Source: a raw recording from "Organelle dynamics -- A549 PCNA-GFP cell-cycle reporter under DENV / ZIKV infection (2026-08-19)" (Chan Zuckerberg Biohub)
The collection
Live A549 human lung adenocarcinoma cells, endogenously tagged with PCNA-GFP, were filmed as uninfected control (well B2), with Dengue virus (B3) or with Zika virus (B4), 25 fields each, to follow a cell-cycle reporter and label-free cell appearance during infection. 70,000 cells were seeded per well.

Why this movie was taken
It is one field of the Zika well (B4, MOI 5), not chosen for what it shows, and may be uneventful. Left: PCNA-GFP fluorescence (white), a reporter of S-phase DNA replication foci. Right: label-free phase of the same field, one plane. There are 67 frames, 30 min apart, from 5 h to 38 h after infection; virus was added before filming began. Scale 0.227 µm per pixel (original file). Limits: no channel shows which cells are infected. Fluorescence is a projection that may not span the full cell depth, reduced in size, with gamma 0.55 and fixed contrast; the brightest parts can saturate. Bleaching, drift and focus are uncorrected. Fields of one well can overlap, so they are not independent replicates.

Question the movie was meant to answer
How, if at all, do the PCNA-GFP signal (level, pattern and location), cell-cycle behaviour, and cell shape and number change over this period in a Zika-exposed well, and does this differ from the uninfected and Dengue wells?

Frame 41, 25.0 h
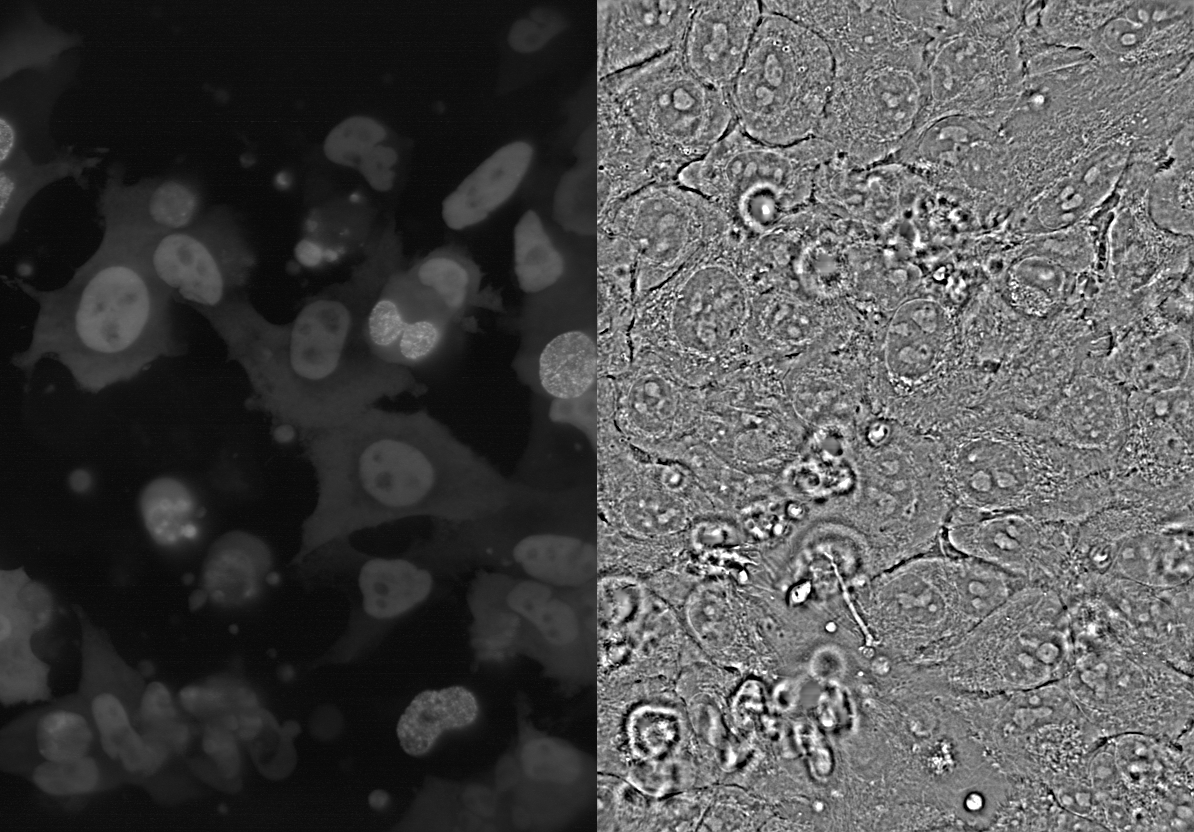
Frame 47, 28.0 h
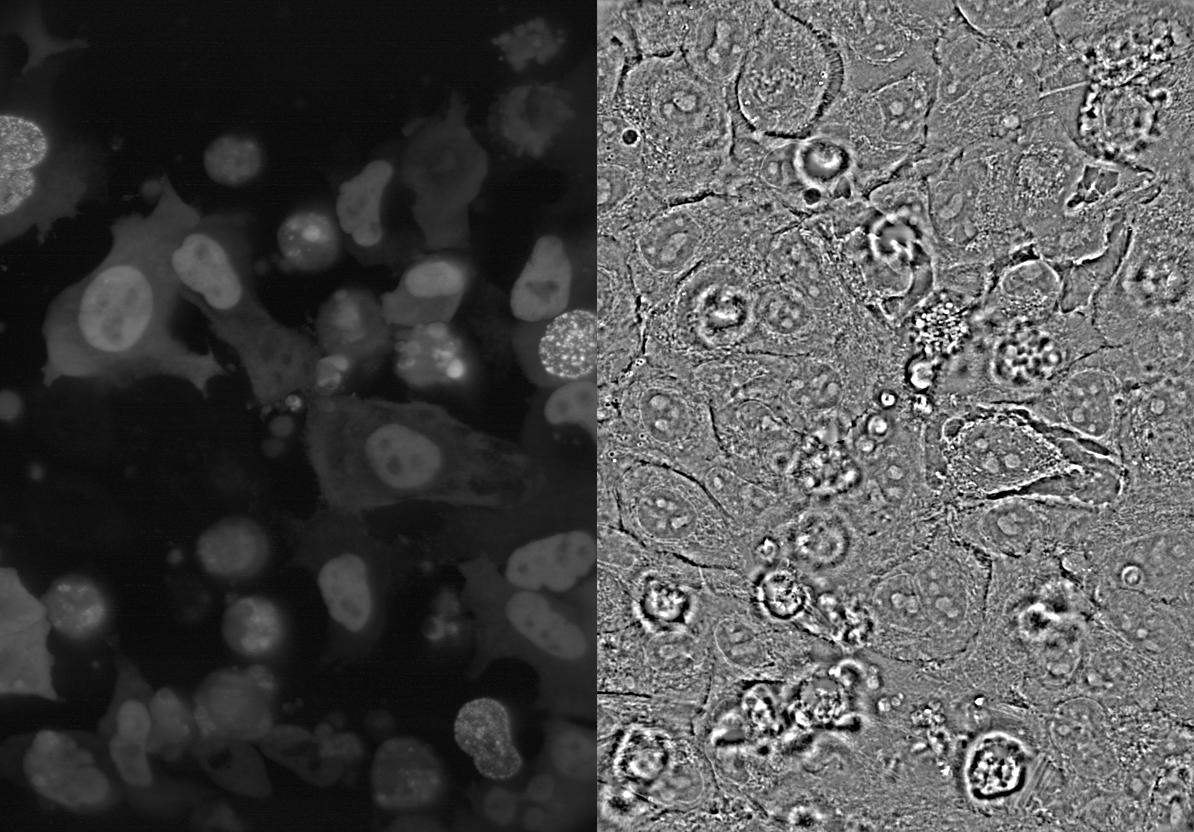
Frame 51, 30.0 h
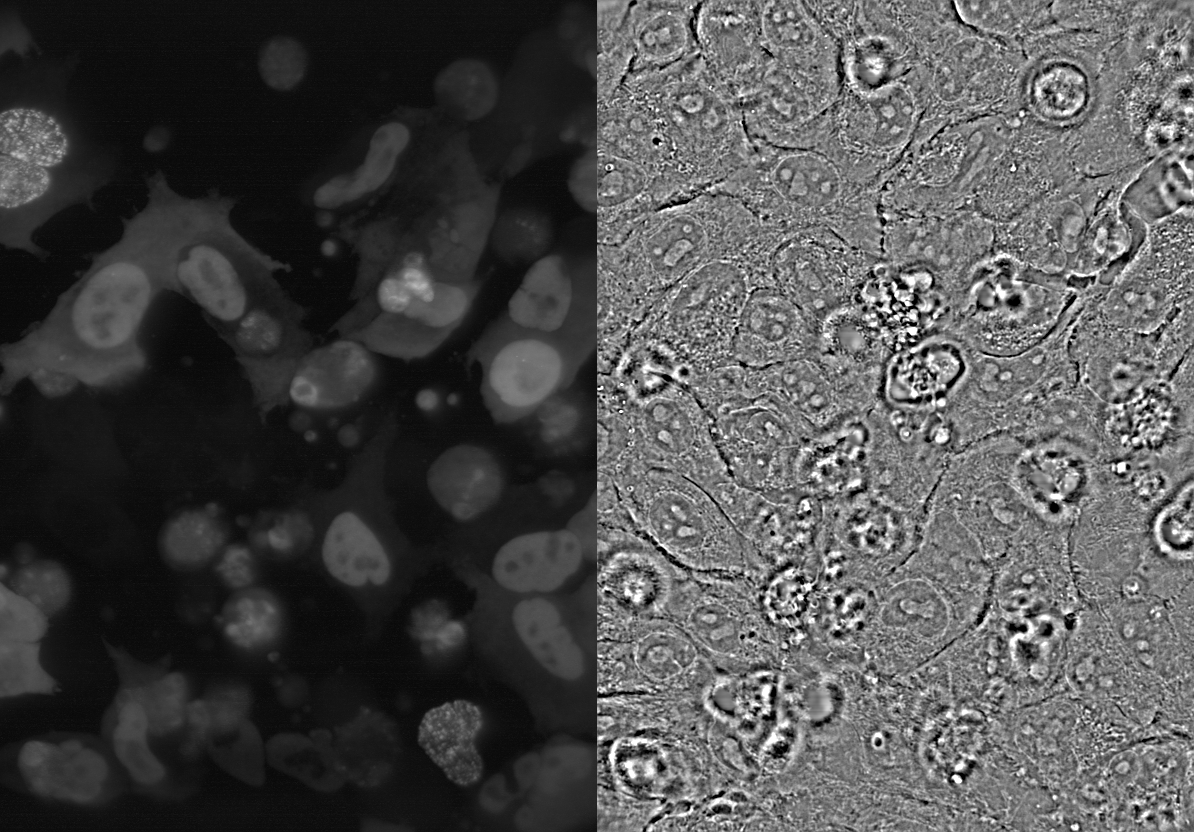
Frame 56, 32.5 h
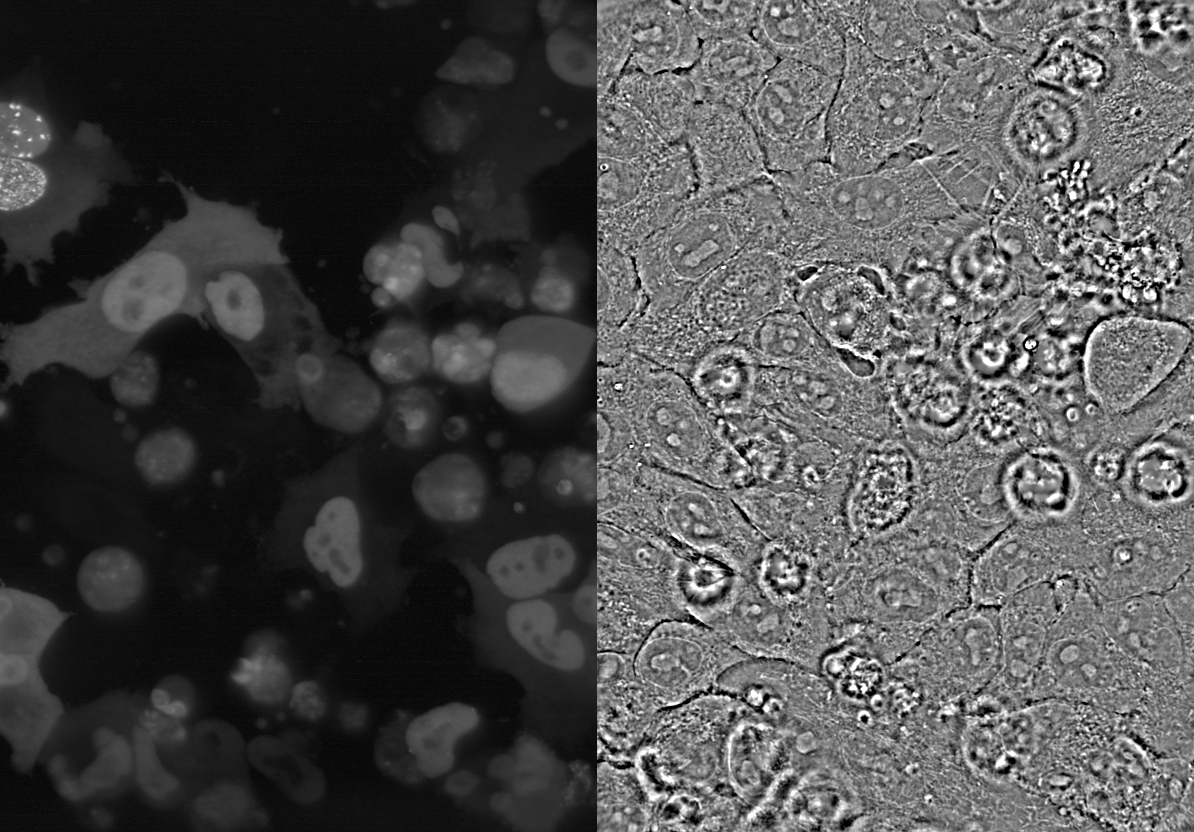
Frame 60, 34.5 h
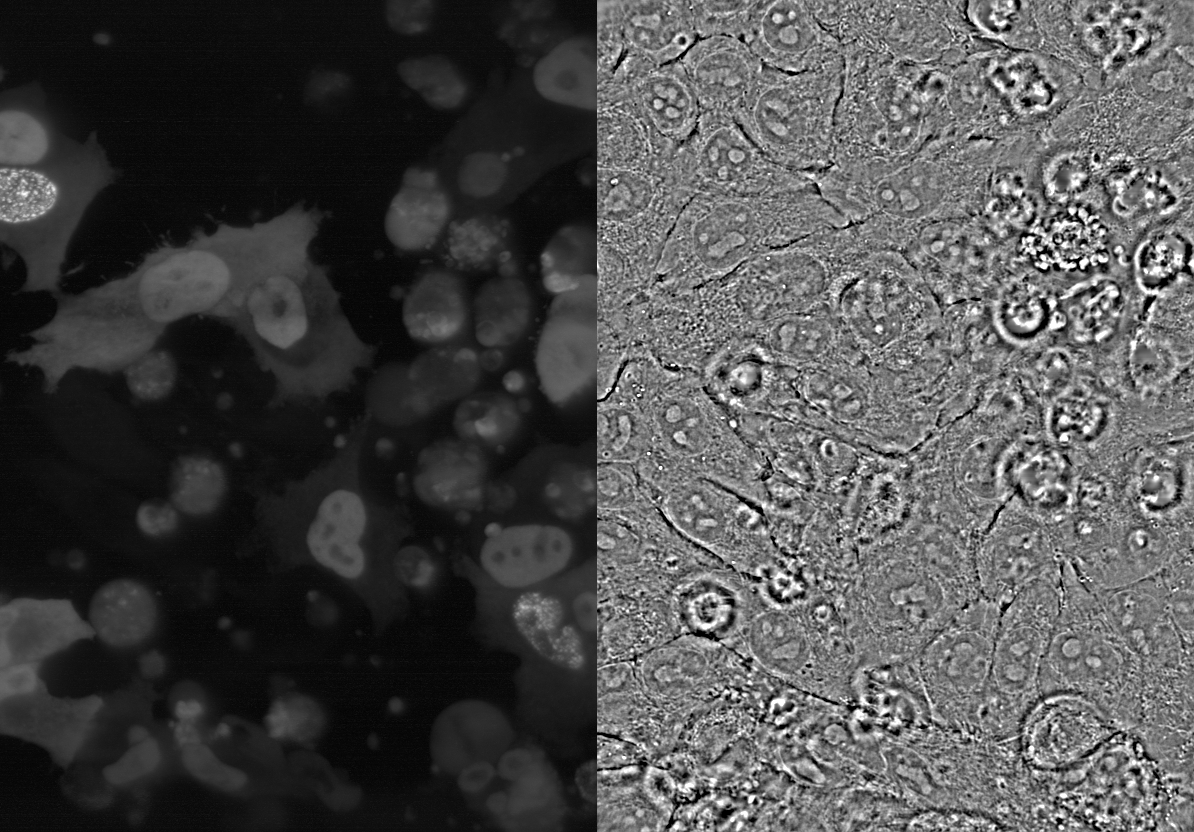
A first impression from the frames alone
PCNA-excluding cytoplasmic voids appear shortly before death in cells that look otherwise intact. In the close-ups the lower central daughter's cytoplasm is even at 25.5 h. At 26.5-28.0 h it holds several rounded dark voids to one side of a still smooth, normal nucleus, and the cell collapses from 28.5 h. Similar dark gaps appear in the process of the never-cycling cell at about 31-33 h, several hours before it is lost by 37 h. The notes describe only late retraction, blebbing and fragmentation. Zika is known from other work to remodel ER and to cause ER-derived vacuolation with non-apoptotic death in some cell types. Vacuoles here would be an early sign of infection that the GFP channel reports by exclusion. Gaps in a thinning, retracting lamella, or swollen endosomes, could look the same.

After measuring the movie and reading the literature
Pocket-like voids in some Zika-exposed cells
In two films from one Zika-exposed well, four cells picked by eye developed dark, watery-looking pockets around the cell body; two then collapsed, and in two the pockets went away first.

Not testable here: what the voids are made of, and whether Zika causes them. There is no membrane, fluid-phase or infection marker and no z-stack, and my attempts to count voids across wells failed their own positive controls.

What is seen is that both cells named by the first reader (2 of 2) develop voids. In the lower central daughter, cytoplasm is even to frame 43; at frame 44 gaps appear in GFP and, in phase, as flat dark pockets with bright rims. They enlarge to frame 47 around a smooth nucleus, and at frame 48 the cell collapses, blebbing. Fine GFP and phase structure correlate at no more than 0.00 in frames 34-43 and at 0.21-0.34 in frames 44-47, against a null SD of 0.04-0.05. At frame 46 GFP is lower than the ring in 11 of 11 pockets and at background in none, but the drop is 5% or less in 4, and a cruder ratio shows no step at onset.

In the second cell, pockets show in phase in frames 52-58, with significant correlation in 53-58, and are gone by frame 60. The cell blebs at frame 65, 3.5 h after they were last seen. 'Shortly before death' therefore fits 1 of 2.

In B4_0090, same well, a third cell forms a honeycomb of pockets in frames 43-48 that is largely gone by frame 50 with its nucleus still present at 51. Correlation peaks at 0.40 but is 0.15 twice before pockets and 0.00 at frame 48 with pockets visible, so it supports this cell only weakly. A fourth, retraction-like, is a refractile mass by frame 64. Of four cells picked by eye, pockets last until collapse in two and regress first in two. Dengue shows clustered small vacuoles in one cell. Sampled controls show no honeycomb, but sampling was unequal and unblinded; I claim no difference between wells.

Could the data form create this? The GFP is a projection that may miss depth, so thin or out-of-range cytoplasm can look like a void, and overlap can fill a hole. Phase is one plane with strong edge contrast, so bright rims need not be membranes. Neither readily explains simultaneous onset in both channels, but both leave vacuole versus retraction gap open (about 50 to 40).

Vacuolation in Zika-infected cells is published; the nearest papers I opened are PMC7508361 and PMC9555206. Monel 2017 could not be opened. What remains as possibly new is regression of pockets in two live A549 cells of one well.

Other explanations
1) Retraction gaps: medium trapped beneath or beside a shrinking body while lamella, border or neighbours stay anchored, septa being retraction fibres or tears (about 40%). FOR: pockets ring a compacting body; retraction fibres at frame 48 of cell 1; the fourth cell (B4_0090 frames 54-62) looks like a body pulled back inside a polygonal outline crossed by strands, a refractile mass by frame 64; weak GFP loss in 4 of 11 pockets fits fluid under or over cytoplasm. AGAINST: GFP residual in 11 of 11 pockets (blur or overlap could supply it); honeycomb of packed pockets; regression without loss of the cell. Both may operate together.
2) Crescents between two overlapping cells or cell-in-cell, cell 2 only (about 15% for that cell): the dim round body is partly wrapped by brighter cytoplasm in frames 60-64.
3) Macropinosome/endosome swelling versus ER: not separable here; sub-cases of vacuolation.
4) Noise, debris shadow, defocus or bleaching (about 5%): cell 1 has no overlying debris in frames 44-47 and both channels change at the same frame. Debris does overlap part of cell 2 and of the honeycomb cell.

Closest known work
Nearest opened: PMC7508361 (passages read): Zika in human myoblasts, paraptosis-like cytoplasmic vacuolation, caspase-independent, TEM at 48 h. Same: vacuoles in Zika-exposed cells. Differs: muscle cells, infection shown, fixed EM; no live single-cell fate in the passages read.
PMC9555206 (passages read): Zika in neural progenitors, 217 of 247 (88%) infected cells vacuole-positive, reduced by heparin. Differs: progenitors, EM.
Monel et al. 2017, 'Zika virus induces massive cytoplasmic vacuolization and paraptosis-like death in infected cells' (PMC5470047): attempted, not available; known only as cited by the two papers above. Whether it covers A549 or reversal was not checked.
Not opened, search opening only: PMC13288479 (A549, clustered Zika replication vesicles); PMC9431523 (Zika cytopathic effect in A549 by impedance); PMC9267113 (methuosis vacuoles in A549 after a drug without virus).
Left as possibly new: only that pockets can disappear before death in living Zika-exposed A549 cells, seen in 2 cells.

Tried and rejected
Automatic phase-void detectors. The first was dominated by debris and found nothing in positive-control frames 44-45; its counts (main 1081, dengue 1021, Zika-0090 244, controls 63 and 87) are not evidence. The second, with debris rejection, recovered none of cells 1, 2 or the honeycomb cell as clusters (main 0, 0090 1, 0138 1, dengue 6, controls 0 and 1), so it says nothing about wells. The GFP black-tophat detector mixed voids with nucleoli and cell-cell gaps; only two individual frame-44 values are used. A check medians mix in neighbours and show no onset step. Sheets requested in checks did not display, so the honeycomb cell after frame 51, B4_0138 and a fuller survey of B2_0077 were not seen. The call budget is spent, so no further test was run for this revision. Changes: claim narrowed to counted cells, interpretation lowered, contrary measurements added, the plain sentence corrected ('lived on for hours' fitted one cell only).

